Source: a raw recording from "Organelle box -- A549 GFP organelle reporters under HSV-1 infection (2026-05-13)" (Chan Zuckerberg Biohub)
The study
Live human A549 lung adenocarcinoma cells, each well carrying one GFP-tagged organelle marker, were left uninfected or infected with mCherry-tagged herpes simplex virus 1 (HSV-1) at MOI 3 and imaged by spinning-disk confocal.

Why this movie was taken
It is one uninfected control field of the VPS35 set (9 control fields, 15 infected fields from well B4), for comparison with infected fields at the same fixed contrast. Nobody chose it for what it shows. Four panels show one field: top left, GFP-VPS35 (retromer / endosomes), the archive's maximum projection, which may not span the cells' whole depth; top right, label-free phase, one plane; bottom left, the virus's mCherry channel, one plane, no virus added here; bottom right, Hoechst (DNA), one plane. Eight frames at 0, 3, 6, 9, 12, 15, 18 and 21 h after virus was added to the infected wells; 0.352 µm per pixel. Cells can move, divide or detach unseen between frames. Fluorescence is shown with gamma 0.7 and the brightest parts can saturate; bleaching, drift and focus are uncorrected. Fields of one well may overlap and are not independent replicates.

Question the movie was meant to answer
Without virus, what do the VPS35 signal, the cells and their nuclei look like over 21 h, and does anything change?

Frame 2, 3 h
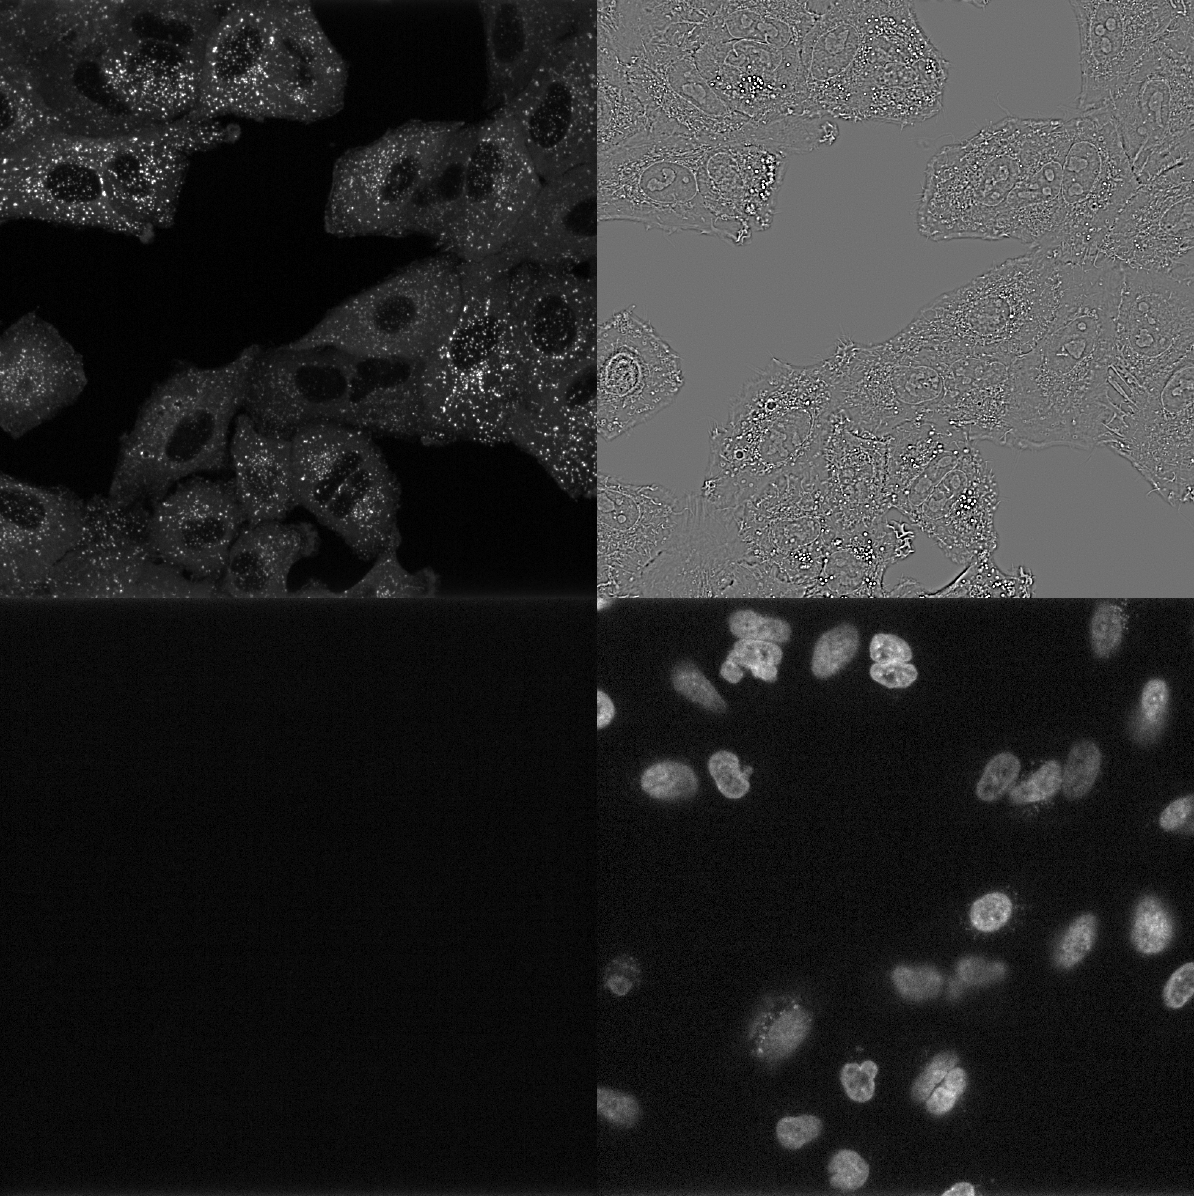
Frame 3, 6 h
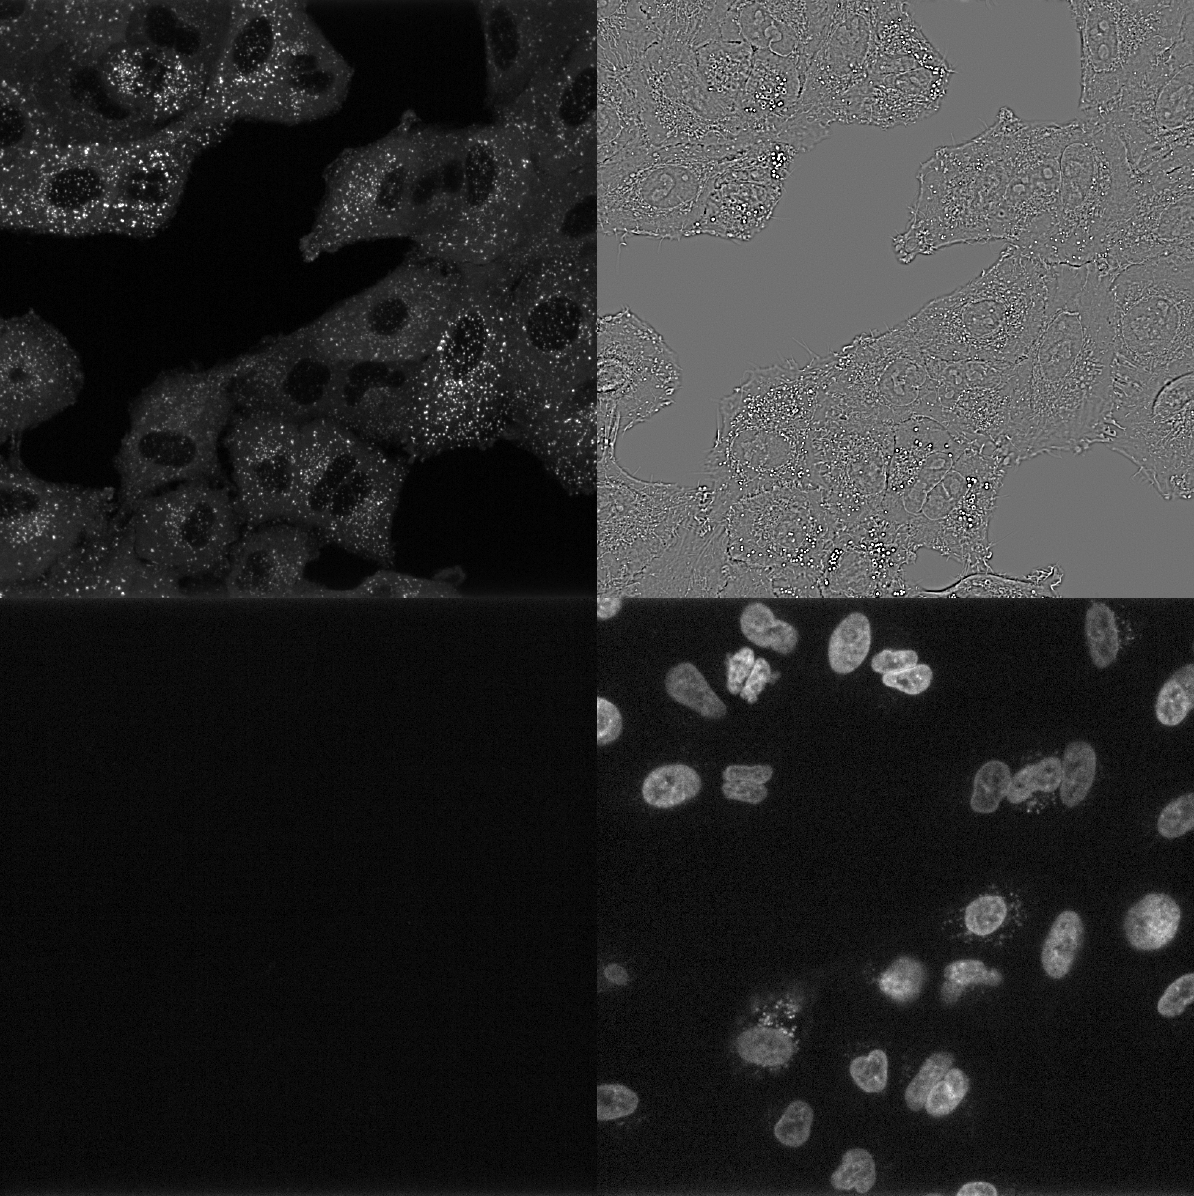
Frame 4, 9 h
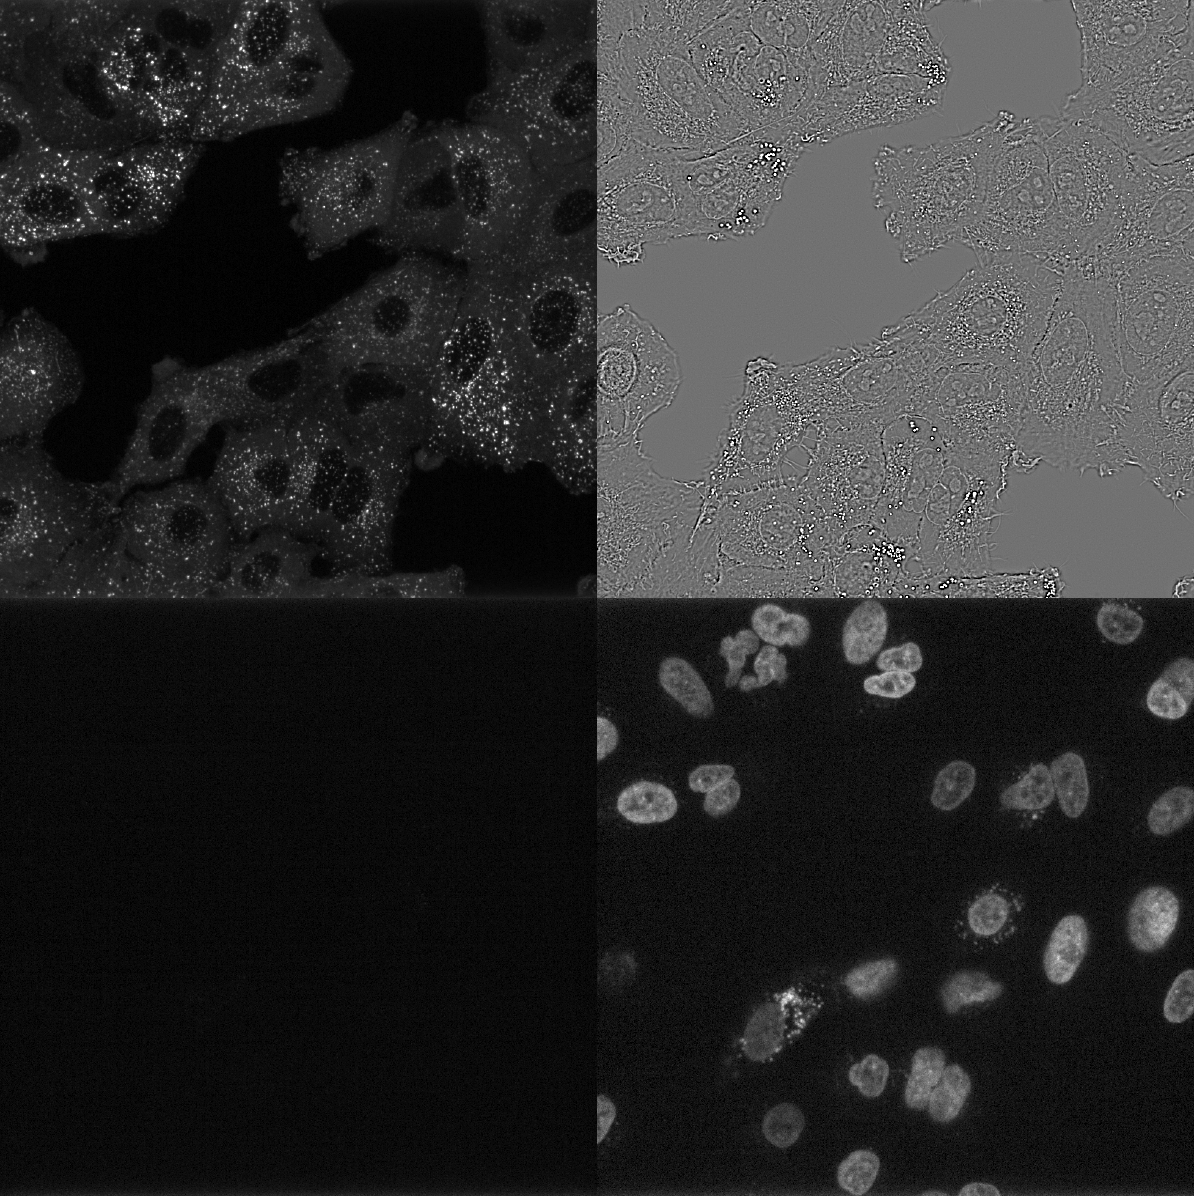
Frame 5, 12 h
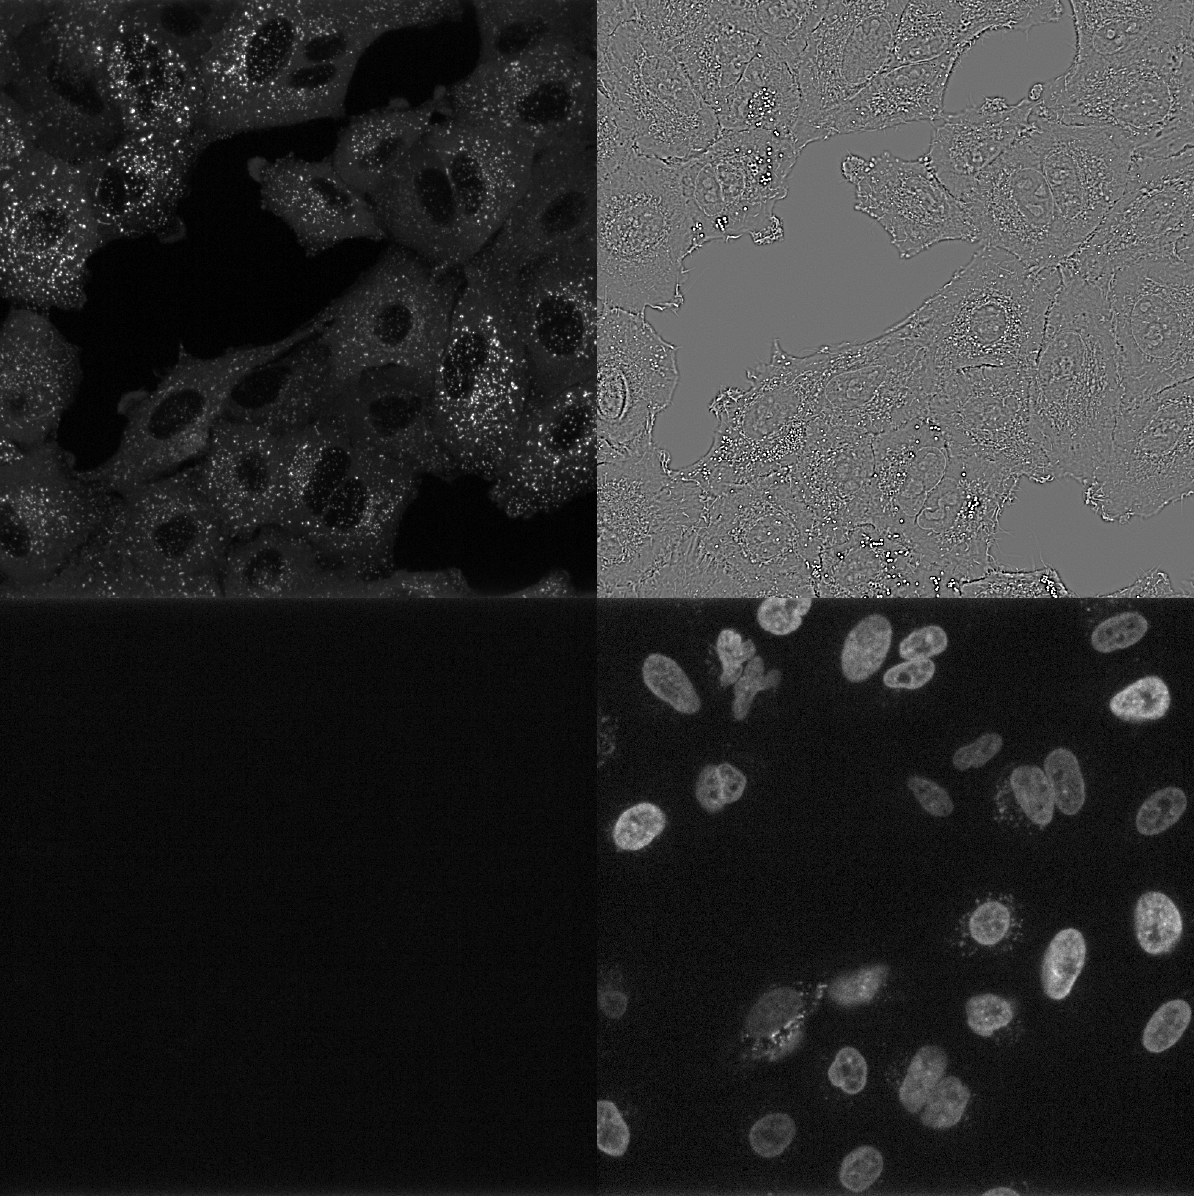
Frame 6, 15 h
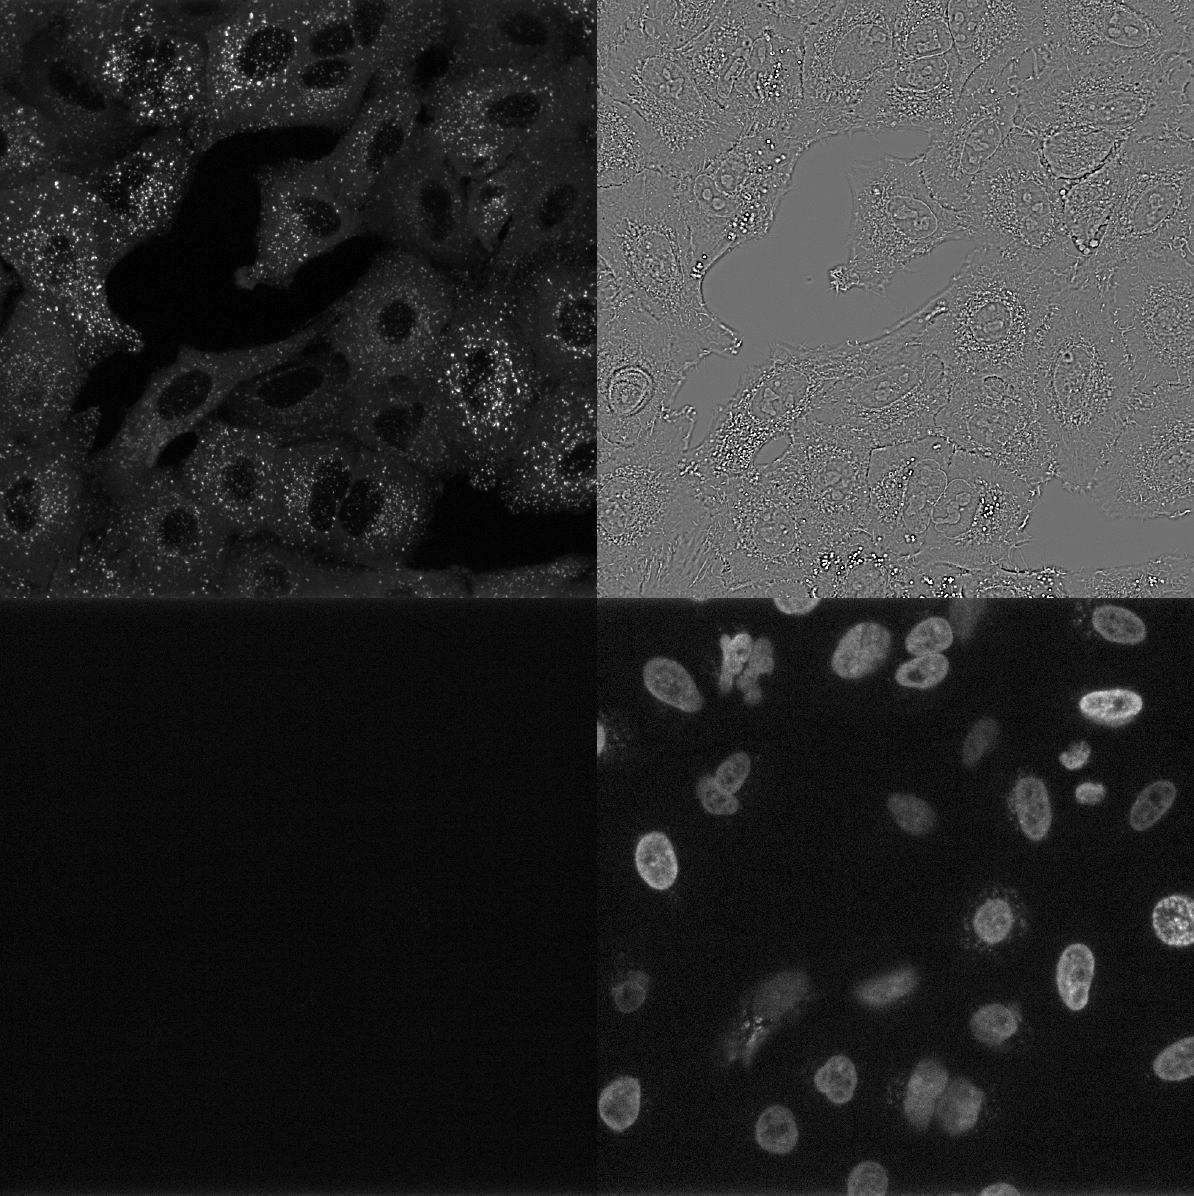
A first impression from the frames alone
Speck-rich cells appear not to divide, while the cells that divide show few or no Hoechst specks. Seen: by my tracking across 3 h steps, the four nuclei with the clearest halos or clusters of Hoechst specks each remain a single nucleus to 21 h. The nuclei replaced by presumed daughters (central free-margin cell, two right-edge cells, upper-island prophase cell) show no obvious specks beforehand. The best internal comparison is the central pair: at 12 h the specks lie beside one nucleus, and by 15 h its speck-poor partner has been replaced by two small bright nuclei while the speck-bearing one persists. The notes do not link specks to division. Known: Hoechst is weakly basic and lysosomes can trap such dyes; slowly cycling or senescent cells often enlarge their lysosomal compartment. Inference: specks may mark a slower-cycling subset, or division may dilute and disperse accumulated dye. Numbers are very small and chance is a strong rival.

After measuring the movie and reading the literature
Speckled cells: link to not dividing unproven
In uninfected lung cancer cells, three cells with the most DNA-dye specks outside the nucleus did not divide in 21 hours, but 8 of 22 speckled cells in four fields apparently did, close to the 36 of 81 others, so a link is not established.

Needed tests that could not be run come first: division calls blind to specks, the five remaining control fields, and markers for lysosomes or arrest.

Some uninfected A549 cells carry small Hoechst-positive specks outside the nucleus. They are not camera noise: a detector finds tens to over a hundred per frame around nuclei in the main field, and 0-2 in its cell-free background. What they are is untested. They overlap VPS35 puncta weakly (r 0.06-0.22 in four cells, strong in only one), so endolysosomal dye is a guess.

The reader's tracking holds. All 4 named cells keep one nucleus to 21 h, and the speck-poor partner of the central pair is replaced by two small nuclei. But not dividing is common: 19 of 27 scorable nuclei here, so four of four arises by chance 22% of the time. One divider in this field, at (75,185), carries 5-7 specks beforehand.

Over four control fields and 103 nuclei, 8 of 22 speck-bearing nuclei divided, against 36 of 81 others (odds ratio 0.73, 95% CI 0.28-1.89, P = 0.63). The broad claim that speck-rich cells do not divide therefore fails at this definition. The test could detect absent or four-fold slower division, but would usually miss a halved rate (power 0.45).

A narrower version is open. Counting only bright specks, 1 of 8 divided against 43 of 95 (P = 0.13). Restricting to interior cells gives 0 of 7 against 38 of 72 (P = 0.012), and to firm divisions 0 of 7 against 38 of 90 (P = 0.04). The three cells with at least ten specks did not divide, and no divider exceeded eight. At 6 h the bright-speck difference is significant even outside the main field, but at 9 h it is not. These are a few of many uncorrected comparisons, and averaging the two times without the main field gives P = 0.38-0.95.

Could the data handling produce this? Hoechst is a single plane, so specks above or below are missed; counts rise with nuclear sharpness (rho 0.35). Dividers were the sharper group, so focus does not create the pattern but may mask one. Three-hour gaps make several divisions presumed, including speck-bearing A_4_0 (40,190). The GFP projection affects only the overlap test. Fields of one well are not independent.

The nearest paper opened shows more lysosomal content in senescent cells; others show that Hoechst can repress proliferation and that weak bases are trapped in lysosomes. None in the passages read ties Hoechst specks to one cell's division. I put chance at about 60% and a rare slow-cycling subset at 20-25%.

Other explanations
1) A rare, heavily speckled slow-cycling, stressed or senescent subset: about 25%. For: 1/8 bright-speck nuclei divided against 43/95; 0/3 with >=10 specks. Against: not significant over all nuclei (P = 0.13), dropping the two top cells gives P = 0.245, the sharp-nucleus subset gives 0.17, and all 3 extreme cells are in one field. No arrest marker. 
2) Focus or geometry: the Hoechst channel is one plane. Speck count rises with edge sharpness (rho 0.35), but dividers are the sharper group (median 0.17 against 0.14), which works against the claimed direction; it could therefore also hide a real difference. About 10%. 
3) Division dilutes specks: about 3%. It cannot explain fewer specks scored before the observed division, though an earlier unseen division could. Daughters were not scored systematically; one product of the A_4_1 bright-double-nucleus mitosis, near (249,100), has 10 specks at 21 h. 
4) Dye load slows cycling: about 2%. Mean nuclear Hoechst did not differ by fate (P = 0.48); dose unknown.

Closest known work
Nearest opened: PMC10152146 (passages): lysosomal content rises about 3-fold in senescent fibroblasts. Same: link between lysosomes and non-division. Differs: induced senescence, no Hoechst specks, no fate tracking in the passages read. Left as new if true: extranuclear Hoechst specks as a per-cell sign of not dividing; not established here. 
PMC11468280 (opened): Hoechst 33342 at >=57 nM represses proliferation in live imaging; population counts. 
PMC6123973 (opened): live DNA dyes cause DNA damage and arrest; it measures nuclear DNA content. 
PMC11623935 (opened): weak-base drugs trapped in lysosomes; no Hoechst specks in the passages read. 
PMC4359223 (abstract only): lysosome number tracks weak-base drug trapping in carcinoma cells. 
PMC5962532 (abstract only): SiR-Hoechst causes DNA damage response and G2 arrest; different dye. 
The literature search was small.

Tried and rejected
Not run, and needed: fate calls blind to specks (I had seen the specks), the other five control fields, lysosome and arrest markers, dye-dose series. 
Camera noise as the source of specks: rejected. VPS35 level or Hoechst brightness by fate: no difference (P = 0.34, 0.48). Dividers had larger nuclei (P = 0.002), expected near division. 
Results against my reading: 6 h, 7 SD Mann-Whitney P = 0.014; one-sided permutation 0.0008, and 0.001 without the main field; not kept as a finding because 9 h gave 0.24 and 0.62. Interior-only at 7 SD P = 0.008-0.012; at 5 SD permutation 0.06. 
Detector faults: it undercounts the lower-left cell at 6 h, and at 9 h counted condensed chromosomes of one mitotic cell (A_4_1, 6 spots); dropping that point barely changes the result. 
Ambiguous lobed or double nuclei (A_4_7 two, A_4_0 one) and newborn daughters were left out. 
'Not real' in the novelty field refers to the broad claim; the narrow one is open. 
Infected wells were not opened.

